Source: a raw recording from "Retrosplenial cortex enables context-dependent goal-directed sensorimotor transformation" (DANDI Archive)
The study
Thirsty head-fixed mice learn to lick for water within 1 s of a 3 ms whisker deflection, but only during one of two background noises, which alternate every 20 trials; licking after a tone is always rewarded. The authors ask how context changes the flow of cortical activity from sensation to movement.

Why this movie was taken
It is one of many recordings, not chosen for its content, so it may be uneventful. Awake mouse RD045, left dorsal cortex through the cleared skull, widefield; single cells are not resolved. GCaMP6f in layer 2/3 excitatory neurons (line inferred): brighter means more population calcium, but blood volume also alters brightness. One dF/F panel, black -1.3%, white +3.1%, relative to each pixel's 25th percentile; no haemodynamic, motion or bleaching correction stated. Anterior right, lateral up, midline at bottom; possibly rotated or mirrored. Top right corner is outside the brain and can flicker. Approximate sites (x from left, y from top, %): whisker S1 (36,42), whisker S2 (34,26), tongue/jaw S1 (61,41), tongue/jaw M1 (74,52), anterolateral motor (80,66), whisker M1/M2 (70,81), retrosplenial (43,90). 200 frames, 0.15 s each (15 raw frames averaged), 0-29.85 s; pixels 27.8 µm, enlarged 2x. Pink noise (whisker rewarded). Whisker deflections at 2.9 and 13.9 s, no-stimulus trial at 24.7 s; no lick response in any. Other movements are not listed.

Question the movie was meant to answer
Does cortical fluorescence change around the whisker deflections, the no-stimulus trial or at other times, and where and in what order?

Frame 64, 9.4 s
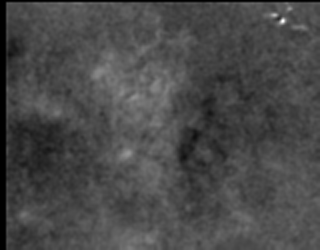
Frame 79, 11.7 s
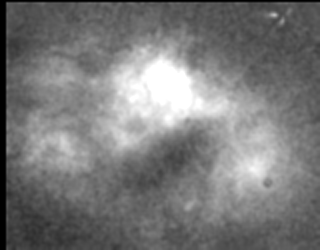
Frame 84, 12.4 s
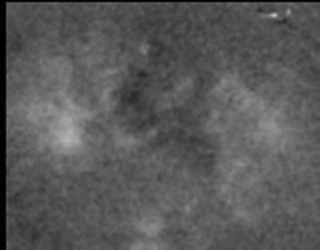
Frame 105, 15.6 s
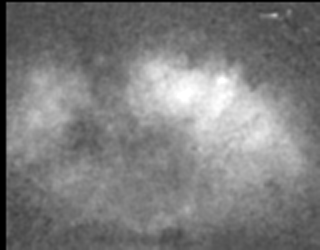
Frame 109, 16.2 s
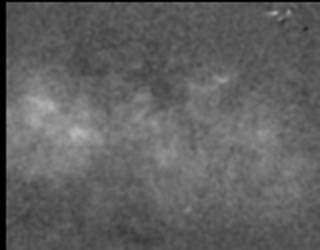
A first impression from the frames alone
A deep somatosensory trough is abolished at the second deflection and does not return. Seen: the core is near the bottom of the scale at 13.5 s, gains 1.7% in the first full frame after the deflection (notes), and is near baseline at 14.4 s. Established knowledge: blood volume usually changes more slowly than this. Inference: either evoked calcium was added to a blood trough that then cleared on its own, or much of the trough was reduced firing that the whisker input reset. The peak lying in the trough core rather than on the whisker sites fits a reset or a release from low activity slightly better than a plain barrel response. If so, the prestimulus trough is partly a neural state and shapes the response. One trial, so chance timing remains possible.

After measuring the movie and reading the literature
Whisker touch coincides with end of brief dimming
In one trial, a patch of sensory cortex that had dimmed for about a second brightened within about 0.15 s of a whisker touch, faster than any other dim patch measured, but the same spot dimmed again under three seconds later and one trial cannot show whether the touch reset it or simply added to it.

The cause cannot be tested here: it needs many deflections in equally deep troughs, and this clip has one. What is seen is real. A patch between whisker S1 and tongue/jaw S1 darkens about a second before the second deflection, and in the first full frame afterwards its core goes from -1.22 to +0.66%. Whisker S1 gains 1.1%, S2 0.6% and anterolateral motor cortex 0.8%. Nothing suggests image movement at that frame.

Two details need correcting. A posterior patch darkens as the core clears, and one part of the trough had begun to recover before the deflection. And the trough does return: the core is at -0.86% by 16.8 s.

Do undisturbed troughs end as abruptly? Over one frame, no: this exit is the fastest of 51 trough episodes in six movies, though the nearest, 1.73 against 1.79%, is unstimulated and may include movement. Over two frames, yes: 12 of 43 other GCaMP episodes match it, as does 1 of 7 in a GFP mouse, which has no calcium signal. No unstimulated moment in this core was as deep, so the depth-matched test could not be made. The event was also picked for its speed, which inflates its rank.

Does starting low change the response? Across ten deflections in three GCaMP mice, whisker S1 exceeds the level expected from its starting point every time, with no relation to that starting point (rho 0.26, p 0.47). S2 shows none either. In the trough core, however, lower starts tend to give larger excess (rho -0.52, p 0.13), and this trial is the largest. That trend favours a reset but rests largely on ten trials, eight of them with licking. The argument from location is weak: signals tend to rise most where they were lowest, and 13% of all times show as strong a relation.

Committed reading (inference): an ordinary whisker response added to a post-burst low, 60%; coincidence, 20%; reset, 15%; movement or blood, 5%. How much of the trough is blood is open, since GFP alone reaches similar depth. Averaging 15 frames and subtracting a fixed baseline cannot create the step, but they hide its exact onset.

The source paper, in the passages read, subtracts the 250 ms before each stimulus and averages, so it would not show this. The nearest paper opened, PMC6510533, already establishes additive ongoing and evoked activity in awake widefield imaging. What is left is one whisker example, worth checking across this mouse's trials.

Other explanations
1. Spontaneous end coinciding with the deflection (about 20%). For: over two frames 12 of 43 other GCaMP episodes end as strongly; some recovery came before the deflection; the rise map correlates 0.75 with about 10.8 s and 0.72 with 20.1 and 22.5 s; per-location one-frame exits are not over-represented at 13.8 s (0.16 against 0.23). Against: fastest one-frame exit of 51.
2. Reset of, or release from, a low-firing state by the touch (about 15%). For: fastest exit, peak in the trough core, core trend rho -0.52 (n 10, p 0.13), spatial depth-against-rise r -0.73. Against: 13% of all times are at least as negative; no trend in S1 or S2; the core is low again within 3 s.
3. Movement or blood (about 5%). For: GFP reaches -1.4% in this core and one frame of +1.15%. Against: no GFP episode of 7 matches the one-frame rise; texture unchanged. Face video is unavailable, so twitches are not excluded. How much of the trough's depth is blood is untested.

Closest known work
Nearest, opened: PMC6510533, Shimaoka 2019: in awake task mice, widefield voltage and calcium show ongoing fluctuations adding linearly to evoked responses. Same principle and modality; differs in visual cortex, many trials and a bilateral reference. Left as new here: one whisker trial, at the bottom of a somatosensory trough. 
PMC3488699 (opened in part), Saka 2012: whisker-evoked haemodynamics in anaesthetised rodents depend on the phase of ongoing fluctuation through linear superposition. 
PMC7026117 (opened in part), McGirr 2020: spontaneous somatosensory motifs relate to evoked variability; it cites smaller responses during depolarised states. 
PMC9722264 (opened in part): responses depend on time since the last slow wave, under anaesthesia. 
PMC12119086 (opened in part): GFP shows blood-related changes comparable to activity sensors. 
Petersen 2003 on barrel cortex states is recalled only; the id I recalled was not in the open collection.

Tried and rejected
Duplicates, texture change and top-right flicker: nothing at 13.95 s, while the latter two flag 8.55 and 1.05 s. Largest one-frame rise anywhere: 13.95 s is 6th of 199. Spatial depth-against-rise: not unusual. My own first claim that unstimulated troughs end just as abruptly was dropped: true over two frames, not over one. 'Equally low' background times were also corrected to 'low, mostly shallower', and the mouse count from 4 to 3. Not testable: 10 ms frames, face video, the rest of the session.

